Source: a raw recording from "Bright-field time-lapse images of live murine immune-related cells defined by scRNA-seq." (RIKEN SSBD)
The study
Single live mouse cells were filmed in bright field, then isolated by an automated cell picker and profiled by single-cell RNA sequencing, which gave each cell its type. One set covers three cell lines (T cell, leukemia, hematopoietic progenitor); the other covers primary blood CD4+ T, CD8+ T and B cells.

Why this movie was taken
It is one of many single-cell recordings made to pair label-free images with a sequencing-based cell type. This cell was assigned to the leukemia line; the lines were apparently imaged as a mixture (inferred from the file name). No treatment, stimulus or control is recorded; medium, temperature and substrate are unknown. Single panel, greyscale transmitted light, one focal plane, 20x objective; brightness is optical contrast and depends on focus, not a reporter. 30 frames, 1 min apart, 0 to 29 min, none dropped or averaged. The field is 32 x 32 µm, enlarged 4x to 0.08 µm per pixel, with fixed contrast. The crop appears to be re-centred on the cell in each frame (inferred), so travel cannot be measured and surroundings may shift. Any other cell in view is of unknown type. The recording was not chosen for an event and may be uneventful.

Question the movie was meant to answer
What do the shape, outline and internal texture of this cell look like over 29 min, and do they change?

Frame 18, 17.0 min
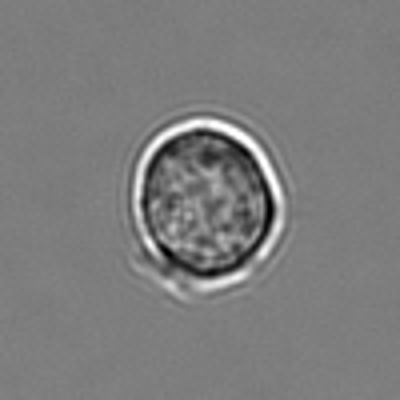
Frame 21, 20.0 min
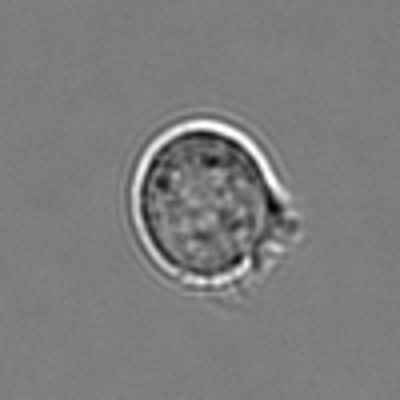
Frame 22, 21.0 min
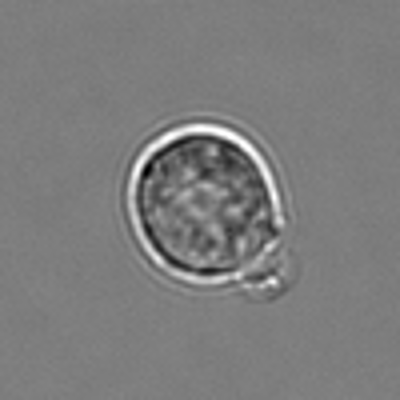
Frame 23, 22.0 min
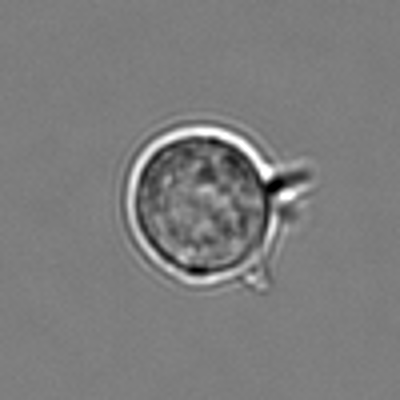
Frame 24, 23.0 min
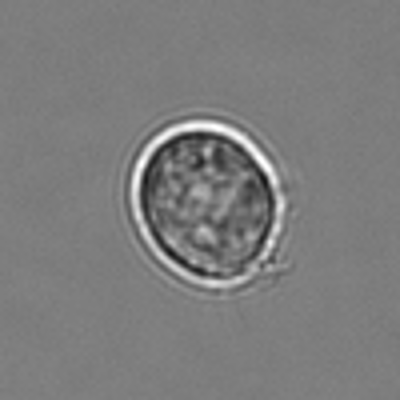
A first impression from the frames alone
One end of the active sector appears to switch on and off at every frame, giving an apparent two-minute alternation. Seen: this end carries a tuft at 18 min, ruffles at 20, a straight process at 22, a sharp fold at 24 and a tuft at 26. At 19, 23 and 25 min it is smooth or only slightly cornered. At 21 min its ruffles have mostly withdrawn into a lobe between the sites. On the off frames the main structure (knob, lobe, tuft, lobe) lies toward the older pole. The notes describe splitting and merging but not this regularity. It breaks at 27 min, when the site stays active for a second frame. Inference: the cortex may oscillate between two sites, or a protrusion may sweep back and forth or travel round the rim (a circus-like movement). Known: cortical contractility and blebs can oscillate or circulate over tens of seconds in other rounded cells. One frame per minute is exactly the sampling limit for a two-minute period, so a faster rhythm could be aliased. The pattern was picked after the fact and rests on about nine frames.

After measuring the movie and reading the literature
Flickering cell edge shows no proven two-minute rhythm
In one filmed mouse leukemia cell, folds on one side of the edge look stronger on every second frame for about ten minutes, but most tests that allow for choosing that stretch afterwards cannot tell this from chance, and one picture a minute is too slow to show a two-minute rhythm.

The test that would settle this, imaging the cell every few seconds, cannot be run. One frame a minute is the sampling limit for a two-minute rhythm, so the true period and its cause are untested.

This leukemia cell stays nearly round and keeps its protrusions in one sector, from the right side round to the bottom; the opposite rim is smooth. The first reader saw the right-hand end turn on and off at every frame from 18 to 26 minutes.

The structures named are real. Two rim measures both rise and fall at each minute from 17 to 26 and break at 27. That is one episode in one cell. It is not a switch: 'off' at 21 minutes equals 'on' at 18 and exceeds 'on' at 26, no window placement separates all on from all off frames (0 of 156), and the peak wanders from -20° to 34°.

Does it exceed chance? In windows chosen afterwards, several tests do (p = .002 to .04). Corrected for that choice, zigzags as long occur in 9% (rim) and 47% (exterior) of shuffles, and the two-frame-period score gives p = .13 to .73; that score detects a synthetic alternation (p = .0025). One corrected test speaks against me: the rim's lag-2 correlation over the whole movie (p = .0075). Its lag-1 correlation, however, is not negative, which a true alternation requires. Fine rim detail is not shared between consecutive minutes, while activity smoothed over 20-30° is weakly alike (+.17 to +.23): a persistent sector with detail that changes faster than the sampling.

A and B also tend to be active in turn in the rim measure (median r = -.31, p = .006), though not significantly before 17 minutes nor in the exterior measure (r = -.08). Slow movement of activity to the right may contribute. It would fit one dominant protrusion at a time; the mechanism is untested.

None of five other movies shows excess alternation, but those scans also miss the main movie's short episode, so this is weak.

Could the data handling produce it? Spatial enlargement and re-centring do not mix frames, no frames were averaged and none repeat. Minute sampling can create an alias, and one focal plane can hide folds. Picking the stretch afterwards is the likeliest source of the regularity.

The nearest paper opened, PMC2668753, describes alternating pseudopods in Dictyostelium about 55° apart every 15 s. Nothing beyond an untested resemblance is left as new. The record reports nothing on this.

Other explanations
1. Alternating or competing protrusions within one front. For: sites 60-95° apart, rim A-B anticorrelation, lag-2 excess. Against: lag-1 not negative, centroid does not alternate, not significant at 1-16 min, exterior A-B r = -.08. Published Dictyostelium interval about 15 s, too fast to follow here. About 0.13.
2. Circus movement round the rim. For: activity moves both ways within the sector. Against: no full circuit; 180-300° looks smooth after the start (that arc also serves as the reference, but the frames show the same). Sweeping within the sector is untestable. About 0.04.
3. True two-minute oscillator. For: the ten-frame zigzag. Against: corrected tests, unequal peaks, break at 27; one sample per half period may be an alias. About 0.03.
4. Focus, crop or frame artefact, or whole-cell rocking. For: one focal plane, so folds leaving focus look 'off'. Against: the rest of the rim stays sharp, no duplicates, small rotation where measurable. About 0.05.

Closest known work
Nearest opened: PMC2668753 (passages read): Dictyostelium without cues splits pseudopods at about 55°, alternating right/left about three times as often as repeating a side; interval 15.3 s, growth 12.8 s. Same: two sites in one front. Differs: crawling amoeba, about 2000 pseudopods, seconds-scale sampling. Left as new: at most a hint of the same in one mouse leukemia cell, not shown.
PMC13011933 (read): reply arguing that protrusions compete locally for a shared capacity; a model for Dictyostelium. Same: fits A-B anticorrelation. Differs: no two-minute rhythm.
PMC10553818 (passages read): local negative feedback on Rac in HL-60 fronts; mentions earlier oscillatory Rac and Cdc42-null fronts that oscillate in width and split. Differs: human cells, optogenetic stimulus.
Not opened (abstract opening only): PMC7877599, position of the last pseudopod stored about 20 s in Dictyostelium; PMC3212573, the pseudopod cycle in liquid-suspended cells; PMC4632591, blebbing as oscillatory dynamics.
No paper on a two-minute alternation in mouse leukemia cells was found.

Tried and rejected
On/off scoring by threshold: A is 'on' at nearly every minute 16-27. Exterior texture: dominated by the 22 min process. Centroid and profile lag correlations: no alternation. Scan-corrected zigzag and two-frame scores: not significant, synthetic control detected; corrected rim lag-2 was significant and is kept as evidence against my reading. My first statement that the rim has no memory between frames was too broad: coarse activity has some. Whole-cell rotation: mostly small, some matches unreliable. Silhouette and contour-following scans in all movies: no excess, but they miss the main movie's short zigzag. First circle fit failed on frame 1; frame 1 was left out of the tests.

